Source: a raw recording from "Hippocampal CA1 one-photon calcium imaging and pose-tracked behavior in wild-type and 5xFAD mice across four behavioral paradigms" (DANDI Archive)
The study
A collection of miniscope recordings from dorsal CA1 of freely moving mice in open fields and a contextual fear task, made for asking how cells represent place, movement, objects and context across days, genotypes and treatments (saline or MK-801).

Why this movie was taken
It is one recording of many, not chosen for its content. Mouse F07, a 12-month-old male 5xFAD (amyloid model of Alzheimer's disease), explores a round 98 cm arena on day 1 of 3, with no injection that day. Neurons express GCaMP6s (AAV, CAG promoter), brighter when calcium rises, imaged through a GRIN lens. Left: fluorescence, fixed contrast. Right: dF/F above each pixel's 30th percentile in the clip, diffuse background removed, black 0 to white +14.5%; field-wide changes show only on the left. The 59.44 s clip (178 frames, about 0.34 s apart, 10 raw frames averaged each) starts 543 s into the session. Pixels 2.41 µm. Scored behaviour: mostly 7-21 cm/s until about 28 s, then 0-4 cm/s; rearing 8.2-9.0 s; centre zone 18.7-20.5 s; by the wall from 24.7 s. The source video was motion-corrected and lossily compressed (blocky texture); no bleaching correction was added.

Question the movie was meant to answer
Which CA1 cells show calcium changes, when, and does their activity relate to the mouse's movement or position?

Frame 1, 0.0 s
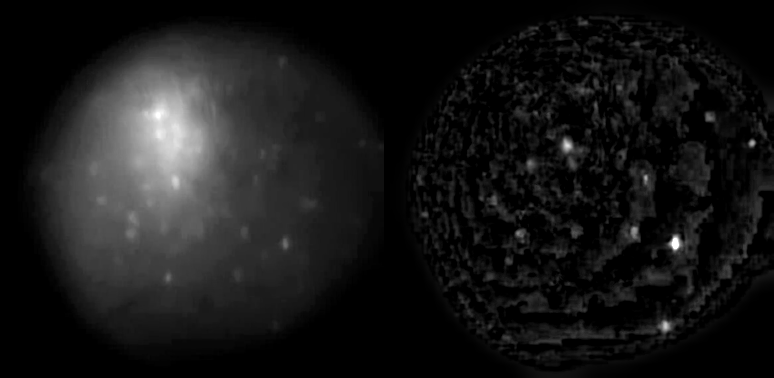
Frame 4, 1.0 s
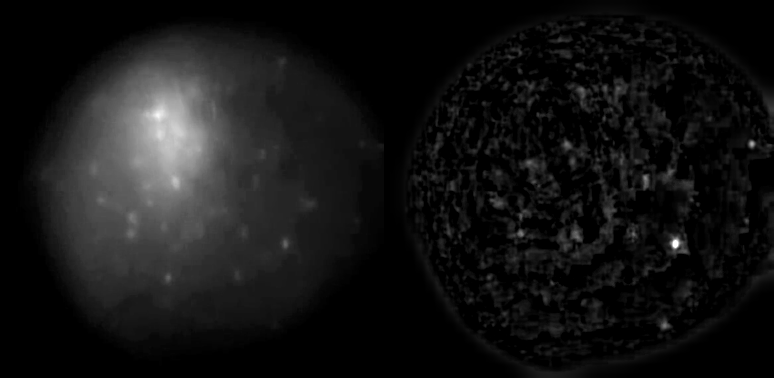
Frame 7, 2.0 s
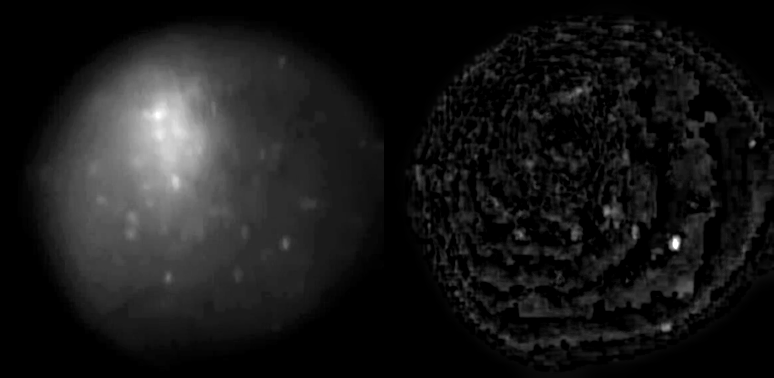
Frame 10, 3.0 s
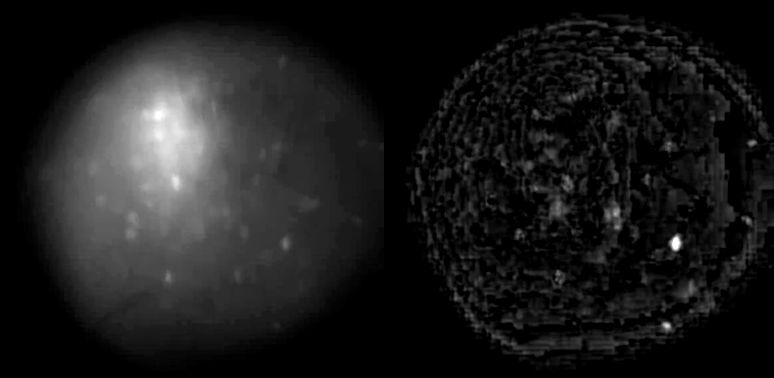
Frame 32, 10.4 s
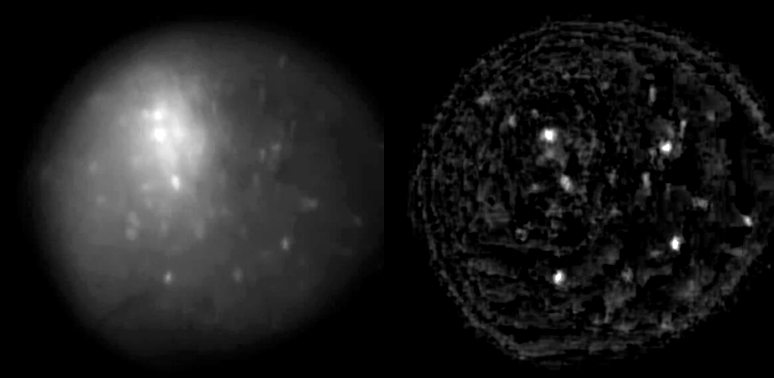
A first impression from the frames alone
Two outer-margin neurons swap activity twice, once as the mouse speeds up and once after it settles. Seen: the first outer-edge cell is raised in the opening seconds, fades by about 3-4 s, is inconspicuous through the run, returns by about 33 s and stays active to the end. The second turns on near 3.7 s, persists through the run and fades as the first returns. Thus the same cell is up at the slow start and in the later rest, and its partner is up in between. The notes report each swap but do not join them. Inference: this could be an opposed pair with positive and negative speed or state tuning, or two place-tuned cells if the start and end locations were near each other. Main rival: the field border and the diffuse light also look alike at the start and during rest, so a state-linked focus or sideways shift at the lens edge could bring one cell into focus and lose the other. Only two transitions were seen.

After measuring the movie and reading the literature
One edge cell for rest, one for running
In one Alzheimer's-model mouse, one cell near the edge of the view glowed mainly when the mouse was still and another mainly when it moved, in both of the two one-minute clips available for that mouse, from different days.

First, what is missing or went against the claim. Only two cells in one mouse, in two one-minute clips, could be tested. Position, demixed traces, the rest of each session and day 3 were not available. Cell A's link to speed disappears statistically once overall fluorescence is removed, on both days, and the A-B anticorrelation is not significant on day 2 (p 0.11).

The swap itself is real. In raw fluorescence, cell A stands 8.8 units above its surround at the start, 1.4 in the run and 14.2 in the later rest; cell B goes 4.5, 14.9, 4.5. They lie 188 µm apart, not 140, and are lit together for several seconds at both swaps. On this movie alone the case is weak: a pair this anticorrelated arises somewhere in the field in 11% of shuffles.

The best support is the same mouse on day 2, which first rests and then moves. The fields register to 0.1 px. A is lit in rest and B in movement (speed r -0.71 and +0.81); 6 of 4,032 ordered ROI pairs are as extreme. B rises in 4 of 4 movement bouts and falls in 3 of 3 lulls, tracking them better than the other 63 regions. Such persistence is not general: only 2 of 9 rest-tuned and 7 of 21 run-tuned regions kept clear tuning.

An optical cause is less likely but not closed. Shifts stayed at or below 0.2 px, and a fixed spot 50 µm from A did not follow speed on either day. However, that spot brightened 24% with A in day-2 rest, and image contrast was slightly higher in rest in two of three regions. Averaging ten frames, compression, registration and resizing could soften timing or distort dim margin values, but would not readily make two spots change in opposite absolute directions. The right panel's baseline can hide weak activity, so raw-panel values were used. Excerpting matters more: one long rest per clip makes any slow signal look state-linked.

An opposed pair is not supported. Within a state the traces are unrelated, and on day 2 both cells were silent for about 10 s. I infer that B follows locomotion and A quiet or low-arousal state; cause and cell type are untested.

Such cells are known: imaged CA1 VIP interneurons divide into 8 immobility- and 20 locomotion-preferring cells (PMC6261953). What remains new is one example in an old 5xFAD mouse, with nothing shown about genotype.

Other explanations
State-linked focus or tilt (~10%).
- Against: whole-field shift ≤0.15 px (day 1) and ≤0.2 px (day 2), right-margin shift ≤0.2 px. A fixed spot ~50 µm from A has r = 0.01 and -0.01 with speed on the two days and constant peak on day 1 (16.3 vs 16.4). B's lost light is not spread wider (sigma 3.3 to 3.6, excess 1573 to 558).
- For: on day 2 that spot rose 24% in rest (10.8 to 13.4), alongside A (6.9 to 15.7), r = 0.33 with A. Fine image contrast was higher in rest in 2 of 3 regions on both days. It is not known whether the spot lies in tissue. A's nearest other ROI is 117 µm away, so a very local tilt is untested.

Field-wide or arousal signal driving A (part of the preferred reading): not separated from speed, see above.

Background or display artefact (<3%). The border glow follows brightness. Absolute raw values still swap: A core 25.6 to 38 while its surround falls 25 to 16; B core 44 to 18.

Place tuning (~10%). Rest was by the wall on day 1 and in the middle zone on day 2, and B is on in all three zones; but there is no x-y track.

Chance agreement of slow signals in two chosen cells (~10%, mainly for A).

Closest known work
Nearest: PMC6261953 (passages read). Two-photon imaging of 28 CA1 oriens/alveus VIP interneurons: 8 stronger in immobility, 20 stronger in locomotion; the former are matched to classical 'theta-off' cells. Same: opposed rest and run preference among single CA1 cells. Differs: identified interneurons, head-fixed, not 5xFAD. Left as new here: only one two-clip example in an aged 5xFAD mouse, with cell type unknown.

PMC6428725 (passages read): CA1 oriens/alveus interneuron calcium differs between locomotion and immobility.

PMC8432898 (passages read): miniscope open field, speed-modulated CA1 cells; in the passages read, its velocity-tuning stability test (stated for septal cells) found no stable tuning over time.

PMC10641898 (passages read): head-fixed CA1 imaging, movement-modulated cells tested by circular shift; population event rate rises from rest to run.

PMC13400744 (passages read): CA1 place cells in immobility, about half positively modulated by behaviour, 4 negatively.

PMC12346443 (passages read): 5xFAD miniscope activity by running, sitting and grooming, at manifold level.

PMC8775446 (passages read): CA1 place cells; not about rest cells in the passages read.

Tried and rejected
- Image shift: registration flat.
- Border movement: explained by brightness.
- Defocus: mostly rejected by width, flux and fixed spot; the day-2 spot and vessel contrast leave some doubt.
- Strict reciprocity: rejected (within-state r about 0; day-2 gap).
- Unique anticorrelation: rejected. 33 day-1 pairs are below -0.7 (null median 15); those pairs average only -0.19 on day 2.
- General cross-day stability: all-ROI speed r agrees at 0.41; pairwise correlations agree at 0.19. One strongly tuned cell, (213,107), reversed sign (-0.73 to +0.69).
- Other mice: strongly speed-linked ROIs (rest/run, |r| > 0.6) were 0/0 of 70 in F08, 1/13 of 51 in F34, 2/2 of 37 in F06. Rest-linked ROIs are few.

